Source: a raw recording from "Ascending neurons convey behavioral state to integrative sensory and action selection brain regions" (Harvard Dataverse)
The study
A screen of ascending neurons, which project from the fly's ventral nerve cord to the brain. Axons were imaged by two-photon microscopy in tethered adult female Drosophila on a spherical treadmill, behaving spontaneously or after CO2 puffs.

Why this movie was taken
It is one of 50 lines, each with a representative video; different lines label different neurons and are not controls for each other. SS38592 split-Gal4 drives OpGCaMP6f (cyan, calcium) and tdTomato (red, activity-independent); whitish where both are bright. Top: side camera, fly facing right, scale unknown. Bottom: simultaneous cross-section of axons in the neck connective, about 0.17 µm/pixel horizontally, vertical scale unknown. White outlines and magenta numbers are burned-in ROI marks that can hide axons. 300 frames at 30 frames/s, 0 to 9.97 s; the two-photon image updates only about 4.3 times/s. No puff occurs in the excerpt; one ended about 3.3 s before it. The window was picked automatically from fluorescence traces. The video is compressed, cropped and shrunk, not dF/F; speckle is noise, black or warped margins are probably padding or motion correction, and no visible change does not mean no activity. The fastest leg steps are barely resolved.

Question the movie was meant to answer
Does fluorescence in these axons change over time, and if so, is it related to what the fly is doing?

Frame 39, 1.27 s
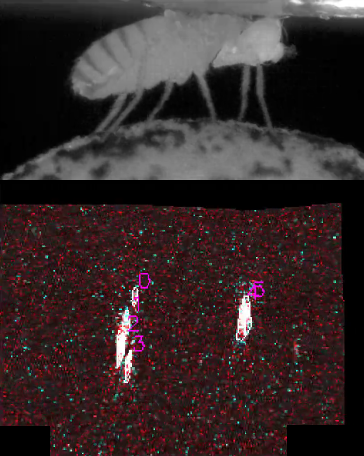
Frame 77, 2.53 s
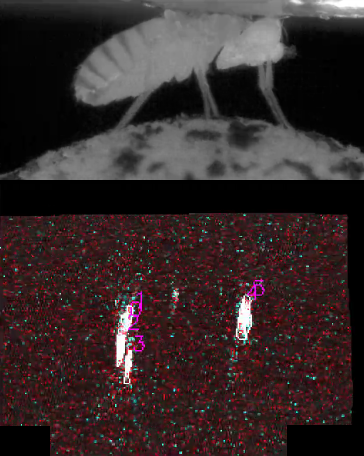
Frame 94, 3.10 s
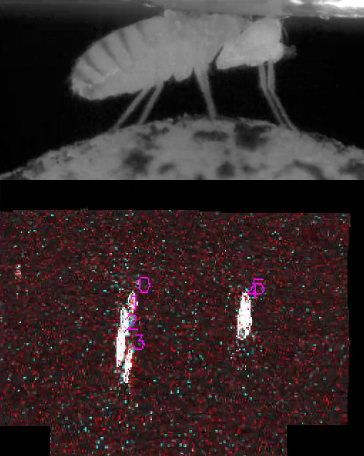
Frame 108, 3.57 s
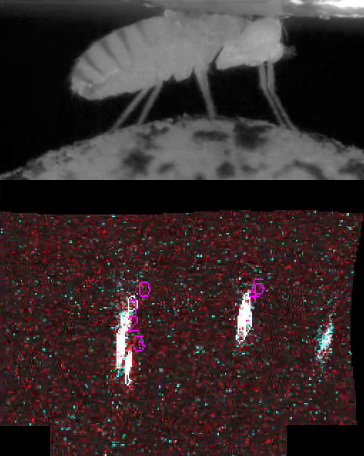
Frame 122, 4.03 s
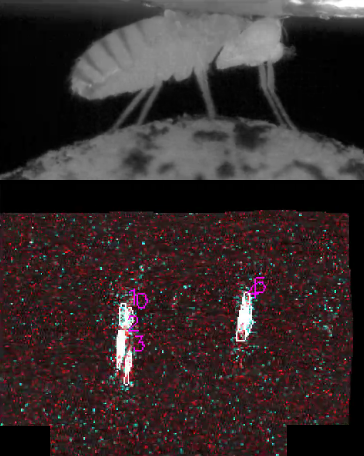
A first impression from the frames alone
An unmeasured process carries more calcium signal in standing than in walking. The frames show this process with nearly equal reporters at 0.57 to 1.0 s, while the fly walks. It is clearly OpGCaMP6f-dominated from 3.12 s, while the fly stands. By the notes' estimates the OpGCaMP6f-to-tdTomato balance is about 1.3 in walking, 1.9 at 3.1 to 3.6 s and 2.3 afterwards, with tdTomato little changed. Displacement accounts for its visibility but does not easily explain a change in one reporter. The inference is activity during stopping or standing, in a process that has no ROI and so would be missing from the ROI traces. Only two walking updates show it, on a compressed display.

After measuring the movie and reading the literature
Unoutlined neck fibre brightens after walking, cause unclear
In one fly, a nerve fibre the authors did not outline showed about 1.5 times more calcium-sensor signal relative to a reference dye in all 25 standing images than in the only 2 usable walking images, but the outlined fibres shift the same way and time since an air puff explains those as well as or better than standing does.

What could not be shown comes first. Whether standing causes this change could not be tested on the fibre itself: it cannot be measured between 0.80 and 3.13 s, the clip has one stop, and raw two-channel data are unavailable. In the outlined axons, where timing can be tested, the test went against standing. A recovery curve from the puff that ended 3.3 s before the clip fits the left group better than rest does, and with a 2 s recovery included the rest term is 0.010 +/- 0.018. That group already rises while the ball turns (rho 0.89 with time).

What is seen is real in the pixels. A slanted, unoutlined fibre lies right of the outlined axons. Its cyan/red ratio was 1.14 and 1.36 in the 2 measurable walking updates and 1.57-2.32 in all 25 measurable standing updates. Red was not lower in walking, ten red-matched standing updates averaged 1.79, and five ROI shapes agreed.

Several measurements weaken it. The ratio depends on brightness (rho -0.66). Fibre geometry and red intensity predict 1.58 and 1.72 for the walking updates, so a third to half of the gap may be sectioning. In one walking update the cyan profile is shorter than in any standing update. The outlined right group's change is not significant by circular shift (p=0.09), and fringe measurements of the left group showed no rise. SS36131 fell slightly in movement, though two other lines rose.

Could handling of the video have produced it? Compression and the authors' contrast limit any number here. Clipping, at 3-4% in walking and 11% in standing, would shrink the gap, and the background is stable. Section displacement and registration warping could produce part of it. The excerpt was picked from fluorescence changes, so a change within it is expected, and it offers only one transition.

The reader's claim that the signal is missing from the ROI traces is true only in that the fibre has no ROI. Threshold-area ratios rise in both outlined groups, so a separate signal is not supported.

The nearest paper opened is the source, PMC10076225, which reports rest-encoding ascending neurons in SS27485. Its text does not name SS38592. What is left as new is one unoutlined fibre in one bout. My reading, an inference, is a calcium rise shared by this line's axons, with puff recovery and stopping not separated. An ROI on this fibre across many unpuffed stops would decide it.

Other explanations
Each with my probability; the first is part of the 70% above.
1. Recovery after the CO2 puff ending about 3.3 s before the clip, or any slow time trend (30%). For: better fit than rest in the left axons and slightly better in the right (0.1212 vs 0.1322 residual sum), rise during walking. Against: for the process itself untested; the right group's terms are within about 2 SE of zero.
2. Movement of the section: a different stretch, or a second fibre of different reporter balance (22%). For: the process is unmeasurable in most walking and five standing updates; geometry and red intensity predict part of the gap; in one walking update (0.80 s) cyan is shorter (9.6) than in any standing one (10.8-13.0); the across-axis colour offset is +0.37 and +0.38 px against a standing mean of -0.09, SD 0.36. Against: red length is the same (11.2, 11.7 vs 11.4), offsets lie within the standing range, both walking values are below the geometry prediction, and outlined axons shift the same way.
3. Projection, clipping, compression or other display effect (5%). For: authors' contrast, shrunk and compressed. Against: clipping acts the other way and background is stable.
4. Generic walking artefact lowering cyan (3%). Against: two other lines rise in movement; SS36131 is nearly flat with a slight fall.
Separate claim, not exclusive: a signal absent from the outlined axons (about 10%); the outlined axons rise too.

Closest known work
Nearest: PMC10076225 (opened, passages): rest-encoding ANs in SS27485 with the same preparation and reporters. Same: neck-connective calcium higher in rest. Differs: another line, outlined ROIs, many epochs, regression. What would be new: only that an unoutlined SS38592 process shows a ratio change, once, with rest not separated from time.
PMC9605690 (opened, passages): a very small fraction of descending axons encode resting, some at the lateral extremities of the connective; similar place, descending not ascending.
PMC11446846 (opened, passages): six BRK ascending neurons drive halting and are recruited in grooming; relation to SS38592 unknown.
PMC6197219 (opened, passages): the imaging method and registration for movement; no result on this line in the passages read.

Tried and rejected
A fixed ROI at a guessed place missed the process; replaced by a tracked ellipse. Fringe ratios of the outlined axons were noisy and showed no clear left change (0.83 in walking, 0.79 at 2.5-3.9 s), which does not support the shared rise; threshold areas, at four levels, did show it. A small structure between the groups was tried as a control but only two updates passed threshold, both standing. Residuals in updates where the process is hidden were too weak to add walking data. Four of the five standing drop-outs are exactly 7 updates apart; body-movement components gave no clear matching rhythm. The abdomen-edge tracker in a check returned a constant and was discarded. The rest kernel did not beat a simple step.

